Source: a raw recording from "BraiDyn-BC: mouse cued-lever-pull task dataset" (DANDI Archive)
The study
An open collection of wide-field calcium imaging with behavioural measurements from 25 mice trained over 15 sessions to pull a lever with the right forelimb after a tone for water. It was made to relate cortex-wide activity to movement and to behavioural change during learning; mice were also imaged at rest and during sensory stimulation under anaesthesia.

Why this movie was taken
It is an awake resting-state recording after training day 15, with the mouse sated. No tones or rewards; the lever is free to pull. Head-fixed male VG1-GC#48 (VGluT1-Cre::Ai162, 194 days) expresses GCaMP6s in excitatory neurons, imaged through intact skull: population signals, not single cells. Olfactory bulbs top, visual cortex bottom, left hemisphere left. Left panel: blue-excited fluorescence, fixed contrast. Right panel: blue minus violet dF/F against each pixel's 25th percentile in this clip, -4.7% (black) to +34.3% (white); some blood-flow signal may remain on vessels. The 59.4 s excerpt has 199 frames, each averaging 9 raw frames (about 0.3 s), so faster events are blurred. Scale not recorded. Sensors: lever pulls 5.1, 50.0-50.3 s; lick contacts 35.9-44.4 s; body movement varies, highest 2 s mean at 34-36 s.

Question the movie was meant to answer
How does activity across the dorsal cortex vary in an awake, uncued mouse, and does it relate to spontaneous movement, licking or lever pulls?

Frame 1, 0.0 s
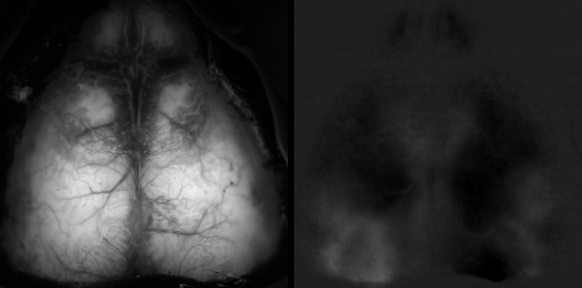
The dorsal cortex here is a sheet of excitatory neurons, from the olfactory bulbs and frontal motor areas through forelimb and trunk somatosensory cortex to retrosplenial cortex along the midline and visual cortex at the back. When these cells fire, calcium enters and binds GCaMP6s, so each patch reports the summed activity of many cell bodies, dendrites and axons, lagging spikes by hundreds of milliseconds and decaying slowly. Callosal fibres and shared thalamic and neuromodulatory input usually make the two hemispheres rise and fall together. In other mouse studies, spontaneous movement and arousal drive much of this cortex-wide variation. With the mouse sated and uncued, the recording can test whether its own movements, licks and two lever pulls do so here.

At the start the cortex is mostly quiet. Sensorimotor and parietal territory on both sides sits at or below its own low-activity baseline, while medial frontal cortex and the midline are slightly higher. The exception is left visual cortex, modestly raised while much of its right counterpart is below baseline. That imbalance suggests local visual activity rather than a global arousal state, perhaps input from the right eye or the tail of an earlier event; one frame cannot say which. The surface vessels are mainly haemoglobin absorption, and a faint branch persists after correction.

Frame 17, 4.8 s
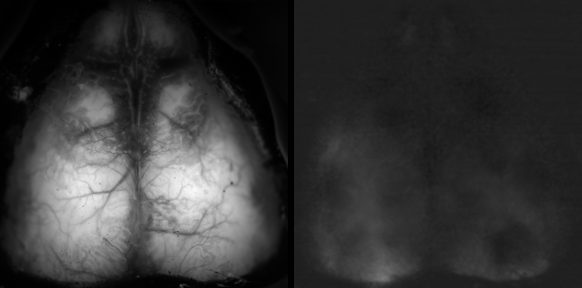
The cortex moves through brief, changing population states rather than staying quiet, all before the first lever pull at 5.1 s. By 0.6 s, excitatory cells in lateral frontal motor cortex and, more strongly, retrosplenial cortex become active on both sides, and the frontal part is already fading at 0.9 s. At 1.5 s the activity is strongest in both visual cortices, especially the right (about 24% against 15%). By 2.4 s most of the cortex has dropped below baseline. A weaker rise returns to retrosplenial and left visual cortex at 3.3 s while right parietal and lateral visual cortex stay low, then fades to a left-biased posterior remnant.

The right-sided peak weakens the earlier idea of steady right-eye input as the cause of the asymmetry. Shared thalamic, callosal or neuromodulatory drive probably recruits both hemispheres, with local circuits setting the balance. The load sensor averages only 0.5-0.6 of the session mean through these events, so strong body movement is an unlikely driver, although edge ghosting at 1.5 s marks a tiny brain shift. The right visual signal more than halves in 0.3 s, and uncorrected fluorescence falls as steeply, so the drop mostly reflects a rapid loss of firing rather than blood flow.

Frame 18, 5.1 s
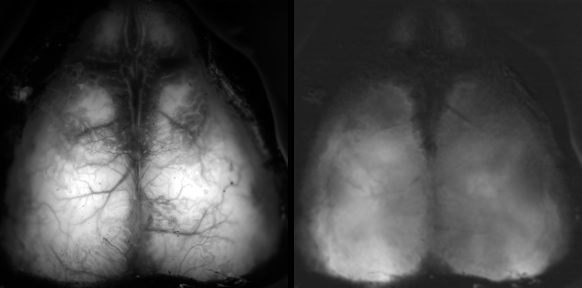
Excitatory cells switch on across almost the whole dorsal cortex within one averaged frame (about 0.3 s), in the same frame as the right-forelimb lever pull. GCaMP6s signal climbs from near baseline over sensorimotor, parietal, retrosplenial and visual cortex in both hemispheres, while frontal motor cortex and the olfactory bulbs rise less. Left sensorimotor cortex is about twice as active as its right counterpart (18% against 9%), as expected if crossed motor and somatosensory pathways for the right forelimb add to a shared drive. But the left lead also covers lateral visual, visual and retrosplenial cortex, and a weaker left bias was present just before the pull, so it is not specific to the forelimb.

Limb control alone does not explain the pattern, because the highest signal in each hemisphere is in posterior visual cortex. A brain-wide movement or arousal input, probably thalamic and neuromodulatory, fits better; the load sensor also rises, to 2.0 times the session mean for 4-6 s from 0.5 before. At this time resolution the frame cannot show whether cortical firing led the pull or followed it through sensory feedback. Vessel edges now stand out in relief, so slight brain motion may contribute locally, but not the broad regional rise.

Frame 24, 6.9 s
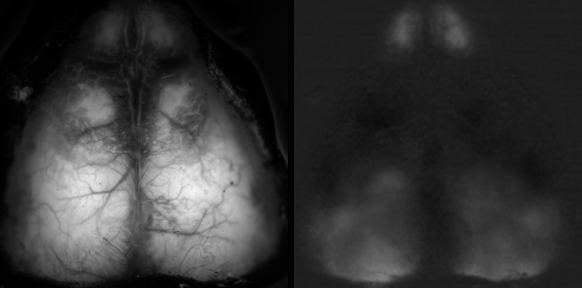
The pull-associated wave of excitation is brief: firing probably peaks near 5.4 s, and the cortex then empties in order from front to back, with frontal motor cortex at half its peak by 6.0 s, the body-sensory patches by 6.6 s and visual cortex by 6.9 s. Right parietal cortex matches the left by 5.4 s and right sensorimotor cortex nearly does by 5.7 s, so the left bias there was mainly a feature of onset. Left lateral visual cortex stays ahead (30% against 22%), which weakens a purely crossed-forelimb account. A paired patch, probably trunk or hindlimb somatosensory-parietal cortex, and the visual cortices outlast the rest, leaving faint remnants at 6.9 s. Posterior areas started higher, but their persistence may also reflect continued body-sensory or visual input after the pull.

The olfactory bulbs follow their own course, brightening to about 5.7-6.0 s and staying raised as cortex falls. Mitral and tufted cells, which use VGluT1, may be driven by sniffing that accompanies movement, though sniffing was not measured. Frontal motor and anterior sensorimotor cortex now sit at or just below baseline, perhaps from reduced firing or a late, incompletely corrected blood-volume increase.

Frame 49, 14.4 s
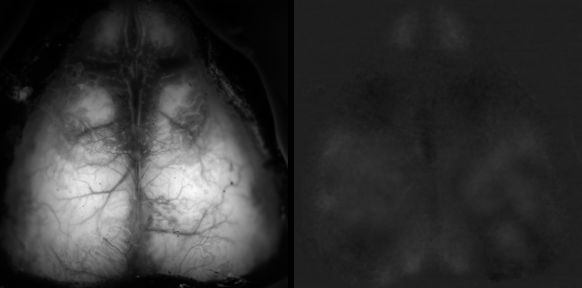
Excitatory cortex produces a strong but local event without a lever pull or lick, and with a different map from the pull response. The pull response dies away by 8.1 s, after a small bilateral frontal-lateral flicker at 7.2-7.5 s. Weak foci in visual cortex (9.0-9.3 s) are followed by lateral somatosensory cortex, probably whisker or face territory, at 10.5 s and by a clear right visual focus at 10.8 s. From 11.4 to 11.7 s frontal motor and lateral somatosensory cortex rise on both sides, the right lateral field more. At 12.0 s right visual cortex fires strongly (about 21%) for little more than one frame, with medial frontal and retrosplenial cortex raised on both sides, while most of left visual cortex stays low.

The paired trunk-hindlimb/parietal patches remain dark and the load sensor is quiet (0.4-0.6 of the session mean), so this is neither one global arousal signal nor feedback from strong body movement. Left-eye input or a gaze shift is a plausible trigger, but eyes were not tracked.

The olfactory bulbs fall below baseline between 8.1 and 9.3 s and stay low through the event, which suggests separate control, perhaps by breathing or local inhibition. By 13.2 s both visual cortices are below baseline, probably from reduced firing; by 14.4 s activity is weak and even.

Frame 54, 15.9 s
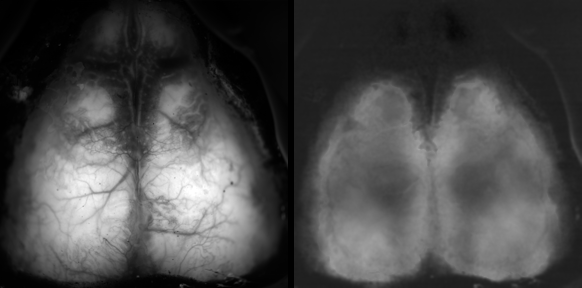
Excitatory neurons across nearly the whole dorsal cortex now fire together with no recorded lever pull or lick, so a broad event like that at 5.1 s does not require either. It starts locally: left visual cortex rises from 14.7 s, then a smaller right visual focus and weak frontal motor patches join by 15.3 s, while sensorimotor-parietal cortex sinks below baseline. By 15.6 s medial frontal-retrosplenial and visual cortex have switched on bilaterally, and by 15.9 s activity is strong from frontal motor to visual areas. A shared arousal or movement-related input is probable. The load sensor is still below its session mean over 14-16 s (0.8), so any movement before this point was weak or brief.

The paired trunk-hindlimb/parietal patches are so far the last and least active, unlike during the pull, when they responded at onset and were among the last to fade. This supports body-sensory feedback there during the pull, but does not prove it. The olfactory bulbs dip at 15.3-15.6 s as cortex rises, so their brightening with the pull is not a fixed part of cortex-wide activation.

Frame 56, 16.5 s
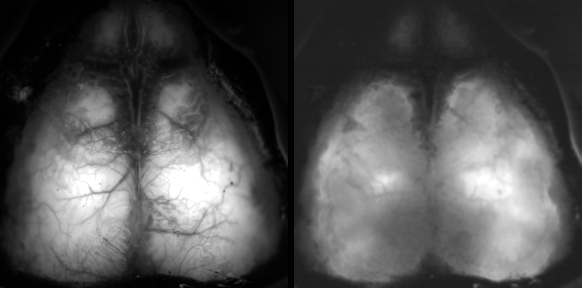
The event turns into a strong body-sensory response. The paired trunk-hindlimb/parietal patches, the least active cortex at 15.9 s, switch on at 16.2 s and are the most active by 16.5 s: they were simply late. Meanwhile retrosplenial and medial visual cortex fall, so excitation shifts from the midline and back into somatosensory cortex.

The sequence fits shared drive followed by sensory feedback from a trunk or limb movement, though motor commands could add to it. The load sensor supports movement here, averaging 3.1 times the session mean over 16-18 s after 0.8 in the two seconds before. The right hemisphere responds more strongly, from its larger patch through lateral somatosensory to lateral visual cortex, which may reflect a left-biased movement; no lever pull occurred. The retrosplenial drop probably reflects reduced firing, perhaps with residual blood-volume signal.

The olfactory bulbs reverse their dip and brighten by 16.5 s, trailing cortical onset as they did around the pull. A delayed bulb response, possibly from sniffing, may therefore be shared by both events.

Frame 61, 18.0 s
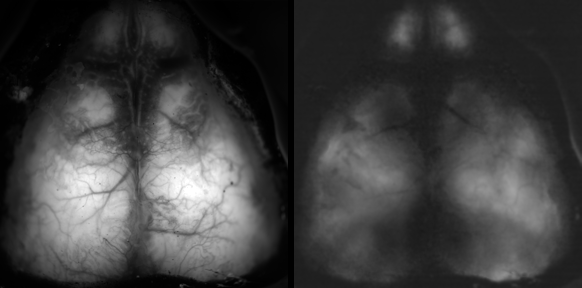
Excitatory drive to body-sensory cortex peaks and then weakens. Both trunk-hindlimb/parietal patches reach their maximum at 16.8 s, the right at the top of the measurable range, and both then decline. Their signal takes about 1.2 s to halve, whereas right visual cortex lost more than half its signal in 0.3 s earlier, so calcium clearance alone does not set this pace and firing probably tapers while movement and its feedback continue. The decline is uneven: retrosplenial and medial visual cortex, already falling, are near baseline by 18.0 s and frontal motor cortex is low, while the paired patches, lateral somatosensory cortex and a right-sided band toward lateral visual cortex linger. Body-sensory cortex thus outlasts frontal cortex, as after the pull, so this order needs no lever contact. Medial visual cortex does not share that persistence.

The olfactory bulbs strengthen until about 17.1-17.7 s and stay high as cortex empties, supporting the delayed bulb response, possibly sniff-driven. Frontal vessels darken by 18.0 s, probably from activity-evoked blood volume that may exaggerate the cortical fall.

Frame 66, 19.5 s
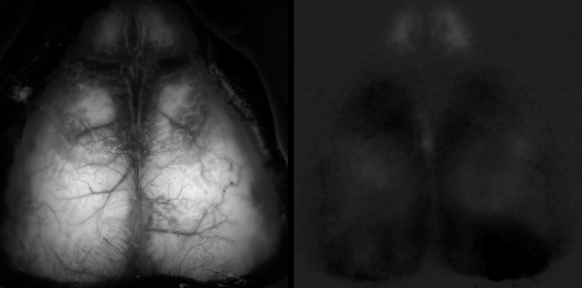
Body-sensory cortex now loses its sustained drive, and activity drops abruptly rather than by smooth decay. The paired trunk-hindlimb/parietal patches and right lateral somatosensory cortex hold most of their signal until 18.9 s, with a small rebound at 18.6 s, then collapse to near baseline by 19.5 s. A plateau with a rebound needs continued firing, perhaps from ongoing body-sensory input.

Left visual cortex rises weakly at 18.9-19.2 s while its right counterpart falls, so visual cortex again shows its own lateralised activity. By 19.5 s right visual cortex is far below baseline, with a sharp front edge near its border with parietal cortex, and both frontal motor areas are also low. The regional shape suggests local suppression of firing; the uncorrected fluorescence falls there just as far, so blood volume is not needed to explain it.

The olfactory bulbs stay bright through 18.9 s and then fade too, but remain the most active tissue.

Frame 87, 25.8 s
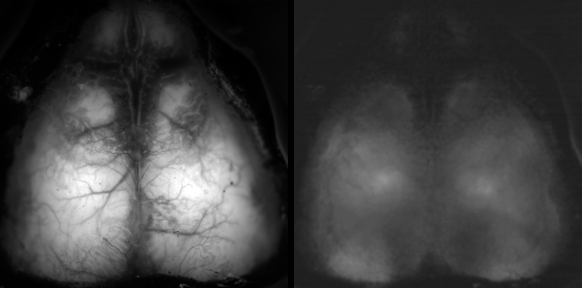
Body-sensory cortex fires in repeated bursts separated by quiet, so the drop at 19.5 s was only a pause. By 20.4 s the paired trunk-hindlimb/parietal patches are strongly active again, the right more broadly, while medial visual and retrosplenial cortex stay low; over the next second activity lingers in lateral visual cortex, mainly on the right. The patch signal is gone by 21.6 s, and by 22.8 s parietal and left medial visual cortex are below baseline while frontal motor cortex is slightly raised. A vessel branch appearing in that trough suggests that residual blood signal contributes.

Visual foci then recover, first on the right (23.7 s) with a weak left body-sensory patch, then on both sides (24.6 s). By 25.8 s nearly the whole cortex is active, most strongly in the patches, now almost balanced between hemispheres. No pull or lick accompanies either burst. Body movement does accompany the first (2.8 times the session mean at 20-22 s, 0.6-0.7 in the quiet that follows), so body-sensory feedback is probable.

The olfactory bulbs drop nearly to baseline at 19.8 s, climb with the burst and peak at 21.3 s, about 0.9 s after the patches. After a small rebound at 22.5-22.8 s they are quiet by 23.4 s and only weakly active at 25.8 s.

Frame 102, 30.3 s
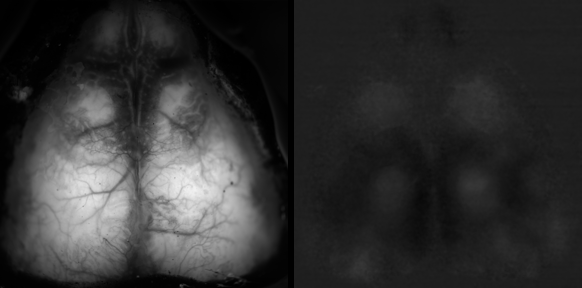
Excitatory cortex fires two more body-sensory bursts, peaking about 2.1 s apart (26.7 and 28.8 s), again without a pull or lick, then falls quiet. The burst that began at 25.5 s strengthens in the paired trunk-hindlimb/parietal patches and lateral visual cortex, and frontal motor cortex has faded by 27.3 s while the patches stay active. After a partial lull at 27.9 s, activity returns across cortex at 28.8 s, then narrows by 29.4 s to the patches on both sides. The load sensor is high through both bursts (2.8 and 2.4 times the session mean) and falls to 0.4 from 30 s. That supports broad movement or arousal drive followed by longer-lasting body-sensory input.

By 30.3 s the patches are weak islands in sensorimotor-parietal cortex at or below baseline, while frontal motor cortex is slightly raised. Loss of drive as movement stops is the simplest explanation, and local inhibition may contribute.

The olfactory bulbs rise slightly behind the patches in the first burst and closely with them in the second, when they are brighter; shared, possibly sniff-related, drive could align them before they too fall to or below baseline.

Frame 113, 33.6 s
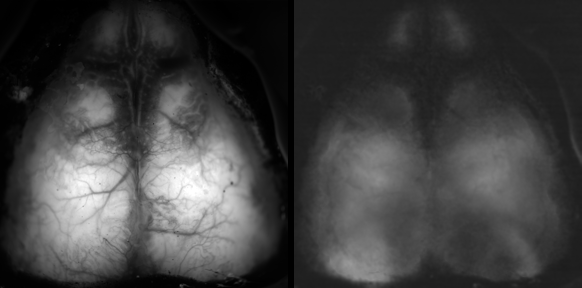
Excitatory cortex passes from deep quiet into another broad event, repeating much of the order seen at 14.7-16.5 s. Both visual cortices fall far below baseline at 30.9 s. Frontal motor cortex then rises weakly on both sides at 31.5 s, and left visual cortex switches on by 32.4 s while the right stays suppressed. By 33.0 s retrosplenial cortex flanking the midline has joined (9% left, 7% right), with a smaller right visual focus. By 33.6 s retrosplenial cortex is only slightly lower, but sensorimotor cortex has overtaken it on both sides, reaching farther forward and sideways than the small patches left at 30.3 s, so probably more of the body map is engaged. Left visual cortex stays as active as the body map.

No pull or lick occurs. The load sensor still averages about the session mean (0.9) over 32-34 s, and its strongest period follows at 34-36 s. The early visual-retrosplenial rise may therefore reflect arousal or movement preparation, with body feedback later; movement onset within these two-second averages is unknown.

The olfactory bulbs, low through 33.0 s, brighten from 33.3 s, again trailing cortical onset.

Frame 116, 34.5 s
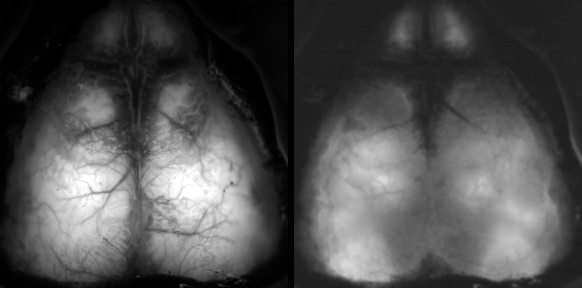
Body-sensory excitation builds first, then most of the dorsal cortex joins in one step as the mouse enters its strongest body movement (34-36 s). From 33.6 to 34.2 s the paired trunk-hindlimb/parietal patches sharpen, the left more active, while frontal motor cortex changes little. By 34.5 s activity jumps across frontal motor, lateral somatosensory and visual cortex, most strikingly in right lateral visual cortex and a band just in front of it, while retrosplenial and medial visual cortex rise least.

Broad recruitment can therefore also follow body-sensory activity, so the broad-then-local order I described at 30.3 s is not fixed. A second surge of movement or arousal-related drive, with continuing body feedback, is probable; no lick or pull has occurred, so neither triggered it. The midline and frontal vessels change contrast abruptly at 34.5 s, so motion or blood-flow signal may contribute locally, but not the regional rise.

The olfactory bulbs brighten steadily throughout, ahead of this second cortical step, consistent with sniffing that builds with movement.

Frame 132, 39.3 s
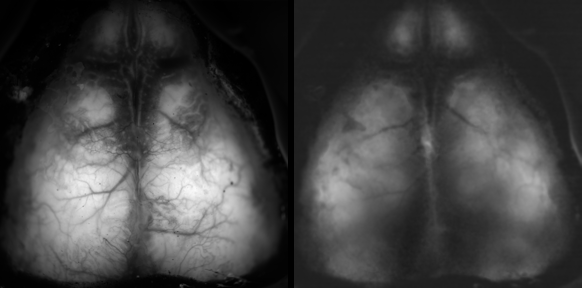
Excitation shifts outward from the trunk-hindlimb/parietal patches to lateral somatosensory cortex, probably whisker and face territory, as licking begins during strong body movement. By 35.4 s both lateral fields are intensely active, the left more so, and frontal motor cortex has risen too. This precedes the first lick contact at 35.9 s, so contact did not start it; whisking, jaw movement or preparation to lick are likelier. The lateral fields stay active as licking begins, then weaken by about a third by 39.3 s although licking continues. Body movement declines over the same period (4.8, 3.5, then 1.8 times the session mean), so their decline follows movement better than licking.

The trunk-hindlimb patches lose their lead but fade only gradually, from 30% on the left at 35.1 s to 24% at 36.0 s and 12% by 39.0 s, as expected if body feedback falls. Retrosplenial and left visual cortex drop to low levels, while a far-posterior right visual focus strengthens from 36.0 s, peaks at 37.2 s, has halved by 38.4 s and is gone by 39.3 s, another one-sided visual event.

The olfactory bulbs dip at 35.4 s, recover by 36.0-36.9 s, then slowly fade. The persistent midline streak lies over the sagittal sinus and probably reflects blood or brain motion, not firing.

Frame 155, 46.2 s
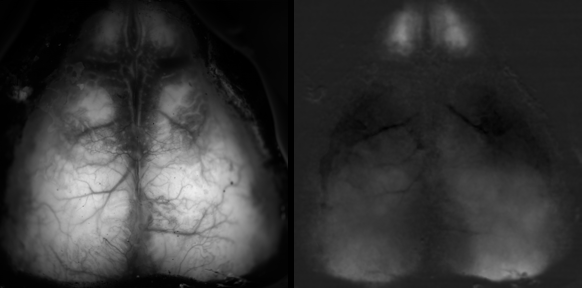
Excitatory cortex holds a sustained active state through the licking bout, and it ends within two seconds of the last lick. From 39.3 to 44.1 s frontal motor and lateral somatosensory cortex stay above baseline on both sides, weakening unevenly to a low at 43.2 s, as ongoing tongue-jaw motor drive and orofacial feedback would predict. Body movement is also moderate throughout (1.3-2.0 times the session mean), so licking is not isolated as the cause. Left visual cortex adds a strong one-sided burst at 39.9-40.8 s, and a small far-posterior right focus outlasts it. Retrosplenial and medial visual cortex stay low.

Around the last lick (44.4 s) nearly all cortex rises together, peaking at 45.0 s, with a new bout of body movement (3.0 at 44-46 s), so a postural movement or arousal shift is likely. By 46.2 s frontal motor and anterior-lateral sensorimotor cortex are at or below baseline, while posterior visual cortex remains weakly active, mainly on the right. Residual blood volume may deepen the frontal trough. The midline streak is gone by 45.0 s, so lick-related brain motion or venous change may have contributed.

The left olfactory bulb falls below baseline at 42.0 s while the right dims but stays raised; both are bright at 46.2 s. Licking may have altered breathing, and a one-sided dip points to nasal airflow or input on that side.

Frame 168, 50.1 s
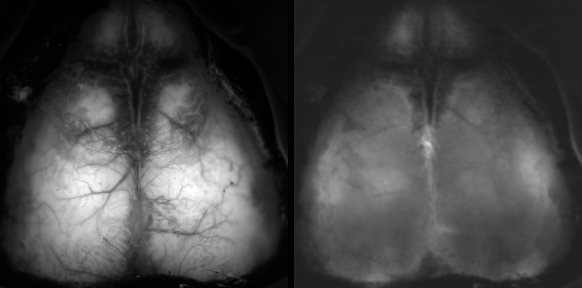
Excitatory cortex builds up for more than a second before the second lever pull (50.0-50.3 s), then activates broadly with it. After quiet through 48.0 s, the left trunk-hindlimb/parietal patch emerges from 48.6 s and weak retrosplenial activity joins by 48.9 s. Retrosplenial cortex peaks at 49.2 s, the left patch keeps strengthening, and lateral somatosensory foci appear from 49.5 s, first on the right, then both sides by 49.8 s. Because GCaMP6s lags firing, the early activity cannot be feedback from the pull. Body movement over 48-50 s is among the lowest in the clip (0.3 of the session mean), so movement preparation or arousal is likelier than a large posture adjustment, and the left bias would suit a right-limb action without proving it. In other mice, dorsal cortex activity predicted self-initiated lever pulls 3-5 s ahead, limb somatosensory cortex generally being most informative (PMC9671502).

At 50.1 s activity jumps across frontal motor and sensorimotor cortex, strongest in both lateral somatosensory fields and the left patch, while most visual cortex rises less. The first pull was strongest posteriorly, so the lever action has no fixed cortical map at onset; accompanying whisker, face or body movement probably shapes it.

The midline streak returns without recorded licking, so it is not specific to licking. The left olfactory bulb brightens from 49.8 s and the right, which had dipped below baseline, by 50.1 s, both trailing cortical onset.

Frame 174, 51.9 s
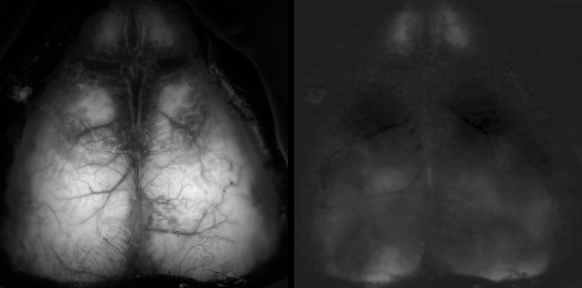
Body-sensory excitation peaks just after the pull ends (50.3 s), then cortex empties from front to back, as after the first pull. Activity spreads into visual cortex at 50.4 s, and by 50.7 s the paired trunk-hindlimb/parietal patches are strongest and nearly balanced, with a smaller focus just in front and lateral on the right. The left bias before the pull is therefore lost again, fitting bilateral postural feedback better than right-forelimb control alone; body movement is now high (3.5 times the session mean at 50-52 s).

Frontal motor cortex falls to half its peak by 51.0 s and reaches baseline at 51.6 s, its vessels dark, so blood volume may deepen the trough. The patches and far-posterior visual cortex outlast it. Onset thus differed between the two pulls but the decay order recurs, as it also did without pulls.

The midline streak is reduced to a trace by 50.7 s while the cortex on either side stays active, so it does not follow its neighbours, favouring motion or sinus blood. The olfactory bulbs strengthen to about 51.0-51.3 s, then fade late, again compatible with sniffing.

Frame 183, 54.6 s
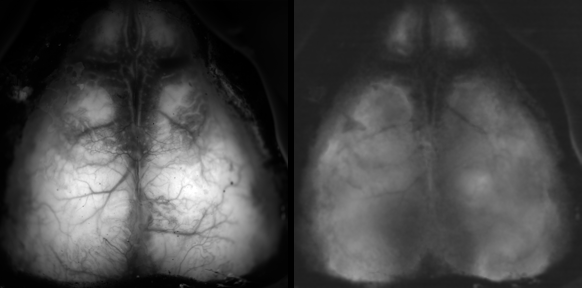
Excitatory cortex passes through a short, deep quiet and then fires broadly again without a pull or lick. Body-sensory activity has nearly gone by 52.2 s, and by 52.8 s both visual cortices lie far below baseline. This symmetric trough contrasts with the earlier one-sided visual events; it probably reflects a shared pause in firing while the mouse is still (load sensor 0.3 of the session mean at 52-54 s), with residual blood-volume signal possibly deepening it.

Weak lateral foci flicker at 53.1-53.4 s, the left stronger, then sensorimotor cortex rises bilaterally at 54.0 s. By 54.6 s frontal motor, lateral somatosensory, lateral visual and left visual cortex are all active, with the right trunk-hindlimb/parietal patch standing out and retrosplenial-medial visual cortex lowest. The load sensor jumps to 3.9 for 54-56 s, so renewed body movement with sensory feedback is likely.

The olfactory bulbs fall nearly silent by 52.8 s but recover weakly at 53.4 s, before the broad cortical rise, so trailing cortex is not a rule. A faint midline streak persists while cortex is quiet, which again favours a non-neuronal source.

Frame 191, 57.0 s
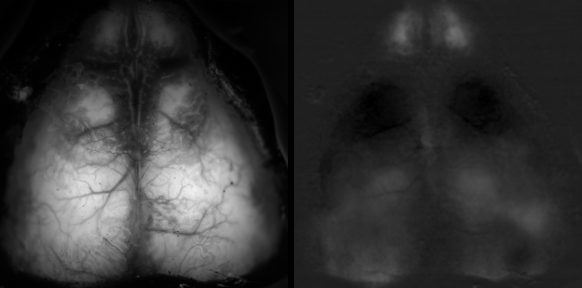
Body-sensory excitation builds within the broad event, and then cortex empties from front to back, again without a pull or lick but during some of the clip's strongest body movement (3.9 and 3.7 times the session mean at 54-56 and 56-58 s). The right trunk-hindlimb/parietal patch leads, and its left partner catches up by 55.5 s, so a one-sided start again becomes bilateral, as continued postural or limb feedback could produce. Lateral and posterior visual cortex stay active through 56.1 s while retrosplenial-medial visual cortex remains low, so even this broad state is selective.

Frontal motor cortex weakens from 55.5 s and is below baseline by 57.0 s, when weak patches and a right-sided band toward lateral visual cortex outlast it. That decay order therefore belongs to spontaneous events as much as to pulls. The dark frontal vessels suggest that delayed blood volume deepens a real fall in firing.

The olfactory bulbs strengthen to about 56.1 s, their highest level in the clip, and are the most active tissue at 57.0 s, compatible with sniffing. The midline streak dims at 54.9 s while cortex rises, then returns, again suggesting a non-neuronal source.

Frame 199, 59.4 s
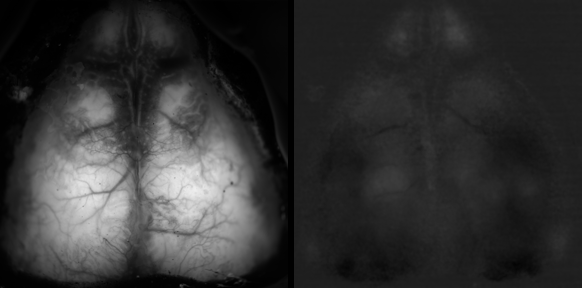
Excitatory cortex completes its front-to-back emptying, and the low-activity state itself moves backward. Frontal motor cortex, deepest at 57.0 s, is already recovering by 57.3 s while the trunk-hindlimb/parietal patches persist to 57.9 s. Left visual cortex gives a brief burst at 57.9-58.2 s with only a small right focus, sensorimotor cortex is lowest at 58.5 s, and both visual cortices are lowest at 59.1 s, the right more extensively. Staggered loss of drive could produce this order as the mouse becomes still (0.5 of the session mean from 58 s), with blood volume possibly deepening each trough.

By 59.4 s frontal cortex is slightly raised and the left patch weakly returns. A similar left-sided start preceded the second pull, so it is not clearly a sign of lever preparation, although the clip ends too soon to exclude a pull. The olfactory bulbs fade nearly to baseline by 59.1 s, again late.

Overall, both pulls accompany broad activation and licking a sustained frontal-lateral state, but similar broad events occur without either. Cortex-wide activity follows the two-second body-movement averages closely (correlation 0.84), most strongly in the trunk-hindlimb/parietal patches (0.86-0.88), so body movement and the arousal that accompanies it are likely common drivers; this is association, not cause.

